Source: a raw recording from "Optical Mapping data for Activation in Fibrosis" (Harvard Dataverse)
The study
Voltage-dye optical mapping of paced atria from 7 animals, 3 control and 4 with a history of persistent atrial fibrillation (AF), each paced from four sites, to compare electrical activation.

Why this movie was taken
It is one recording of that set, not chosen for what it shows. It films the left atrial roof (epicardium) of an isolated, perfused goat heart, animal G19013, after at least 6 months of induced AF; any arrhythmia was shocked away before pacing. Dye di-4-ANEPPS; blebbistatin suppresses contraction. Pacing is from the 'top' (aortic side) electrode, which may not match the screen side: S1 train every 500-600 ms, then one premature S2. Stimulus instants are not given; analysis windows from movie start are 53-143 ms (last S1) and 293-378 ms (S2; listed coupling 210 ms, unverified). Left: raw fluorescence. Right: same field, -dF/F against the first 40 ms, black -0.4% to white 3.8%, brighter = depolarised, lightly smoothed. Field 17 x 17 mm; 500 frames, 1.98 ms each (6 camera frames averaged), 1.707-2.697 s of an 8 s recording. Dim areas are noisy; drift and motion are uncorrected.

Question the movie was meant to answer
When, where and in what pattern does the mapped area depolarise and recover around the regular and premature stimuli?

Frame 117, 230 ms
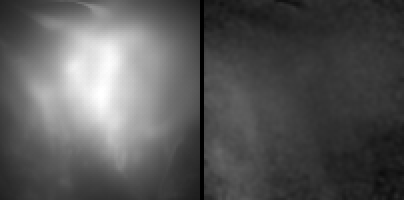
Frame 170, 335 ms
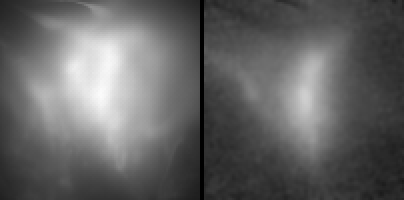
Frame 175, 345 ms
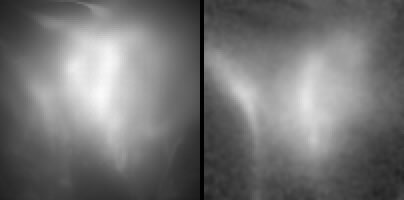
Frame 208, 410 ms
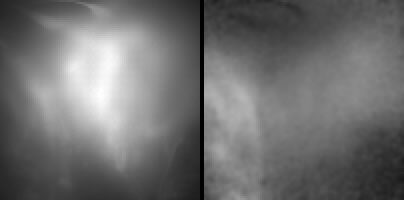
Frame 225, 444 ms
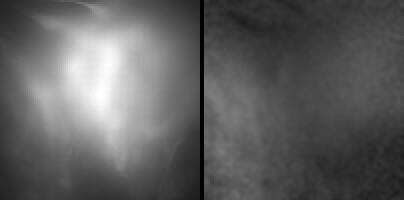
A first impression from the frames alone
The premature wave stalls at the flank border, leaves an unexcited pocket, then fills it in two steps. Seen: at 345 ms the border band is strongly depolarised while the tissue beyond it is still dark. At 366 ms the band has widened and the lower tissue is active, but an outer pocket stays dark; it fills by about 376 ms. The notes measure a partial, stalled rise before the main upstroke and an apparent speed near 0.1 m/s, against about 0.5 m/s for S1. Known: near-failure at a discontinuity followed by late activation from several sides is a substrate for re-entry. Inference: the flank signal was about 90% recovered some 40 ms before S2 reached the border, so simple incomplete repolarisation does not easily explain the stall. Refractoriness outlasting repolarisation, or source-sink mismatch at a poorly coupled border, fits better. The first step may be scattered or electrotonic signal from the border or a deeper layer.

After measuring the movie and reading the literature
Early beat stalls at an atrial border
In one early beat in one goat atrium with a history of persistent atrial fibrillation, excitation nearly stops at a border for about 30 ms before the tissue beyond fires, and the weak first rise seen there is mostly a copy of the border's signal.

Tests this claim needs and lacks come first: no coupling series, no other pacing site of this animal, no microelectrode or tissue data. The cause of the stall is therefore untested, and the finding rests on one premature beat.

Seen. The premature wave reaches the inner border of the left flank at about 337 ms and nearly stops. The outer flank fires at 372 ms. The delay is 33.7 ms, against 5.9 ms for the regular beat and 13.9 ms for a later third beat. A two-step upstroke covers 9-19 mm2 in this beat and under 4 mm2 in the other two, under four detector settings. Motion and display do not explain it. Frame averaging and smoothing act over a few milliseconds and cannot create the delay.

Two measurements weaken the comparison. Inside the flank the regular beat runs down the screen, not outward, so it may enter by another route. The third beat, which does run outward, is also slow.

Filling is staged: weak creep along the border at 348-356 ms, activity at the lower end at 354-358 ms, the middle border at 360 ms, and closure on the outer pocket at 366-374 ms.

The first rise in the outer pocket is mostly a copy of the border signal. Its size relative to the border matches that in the third beat, when the border lights first (0.265 and 0.271). Using the third beat's factor, 384 of 412 pocket pixels lose the step. Sideways light, passive current and a deep layer could all do this. The check fails in the lower tissue (24 of 256 pixels agree) and does not carry over to G19004. So local early excitation there is not excluded.

Inferred. The flank recovers last from the regular beat, so late recovery may contribute, more than the first reader allowed. But it is about 88% recovered, and drift probably inflates the lag. Structure or a different layer remain open.

Other movies. One of five, G19004 (AF), has a comparable premature-beat patch, with a 34 ms delay against 2-4 ms in three other beats. The other two AF animals and two controls show little, including two at shorter intervals, so prematurity alone is not enough. Two AF animals are too few to claim anything about AF.

The nearest paper opened, PMC8496790, already reports that premature beats enlarge slow areas in AF goats and add a line of block in one example. What is left is the fill order of this pocket and the caution that such first steps can be spill-over. The finding is an ordinary instance of a reported effect. No immediate re-excitation of the pocket is seen; the next beat comes about 270 ms later.

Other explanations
Cause of the delay, not mutually exclusive, none tested:
1. Late-recovering or still refractory flank tissue, with or without refractoriness outlasting repolarisation: favoured, about 45% as main cause. For: latest recovery lies in the flank. Against: about 88% recovered.
2. Structural slow line or source-sink mismatch: about 35%. For: the late third beat also crosses slowly (14 ms). Against: S1 delay is 6 ms, although S1 may enter by another route.
3. Different route or layer: about 20%. For: S1 direction differs in the flank, the lower end fires early, and the lower tissue is not explained by spill-over. Against: nothing direct; depth cannot be seen.
Source of the first step: optical spill-over (scatter, glare, defocus) against passive current or a deep layer; same scaling fits all, the 3 mm reach favours light. Partial local excitation is disfavoured in the outer pocket but not in the lower tissue.
Prematurity alone is not enough: two movies at shorter intervals (170 and 182 ms) show little.
Motion or display artefact: very unlikely.

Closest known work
Nearest: PMC8496790 (opened): same data set; premature beats enlarge slow areas and can add a line of block in AF goats. Left as new: the fill order of one pocket and the matched-beat check that its first step copies the border signal.
PMC4533242 (opened, passages): premature stimulus forms a block line in dog infarct border zone, the wave goes round and re-enters; ventricle, and re-entry follows.
PMC9901579 (opened, passages): biphasic optical upstrokes handled as dissociated local conduction in sheep ventricle; no matched-beat check in passages read.
PMC4164003 (opened, passages): scattering prolongs optical upstrokes; introduction cites dual-humped signals over intramural re-entry; ventricular simulation.
PMC6798176, PMC4400155 (openings only, not opened): conduction, optical averaging and upstroke shape.
PMC4729779 (goat, premature stimulation): not in the open collection.

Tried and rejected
Motion, repeated frames and saturation; the flank-only registration returned zero everywhere and is not informative. Display processing: the raw panel agrees, but both panels are 6-frame averages from one excerpt. Averaging (about 2 ms) and smoothing cannot make a 20 ms plateau or 28 ms extra delay; optical projection through the wall and sideways can make the first step, and may hide depth. True deconvolution not attempted; a linear subtraction was used, checked with the factor taken from another beat. Subtracting leaves 5.5% of pocket amplitude at 352 ms but 23% at 364 ms, so the wave is already creeping in before the main upstroke. Clean detour from below: not supported on its own, since the border fires near y60 at 360 ms, the upper arm closes inward and the uncorrected pocket gradient points outward and down.

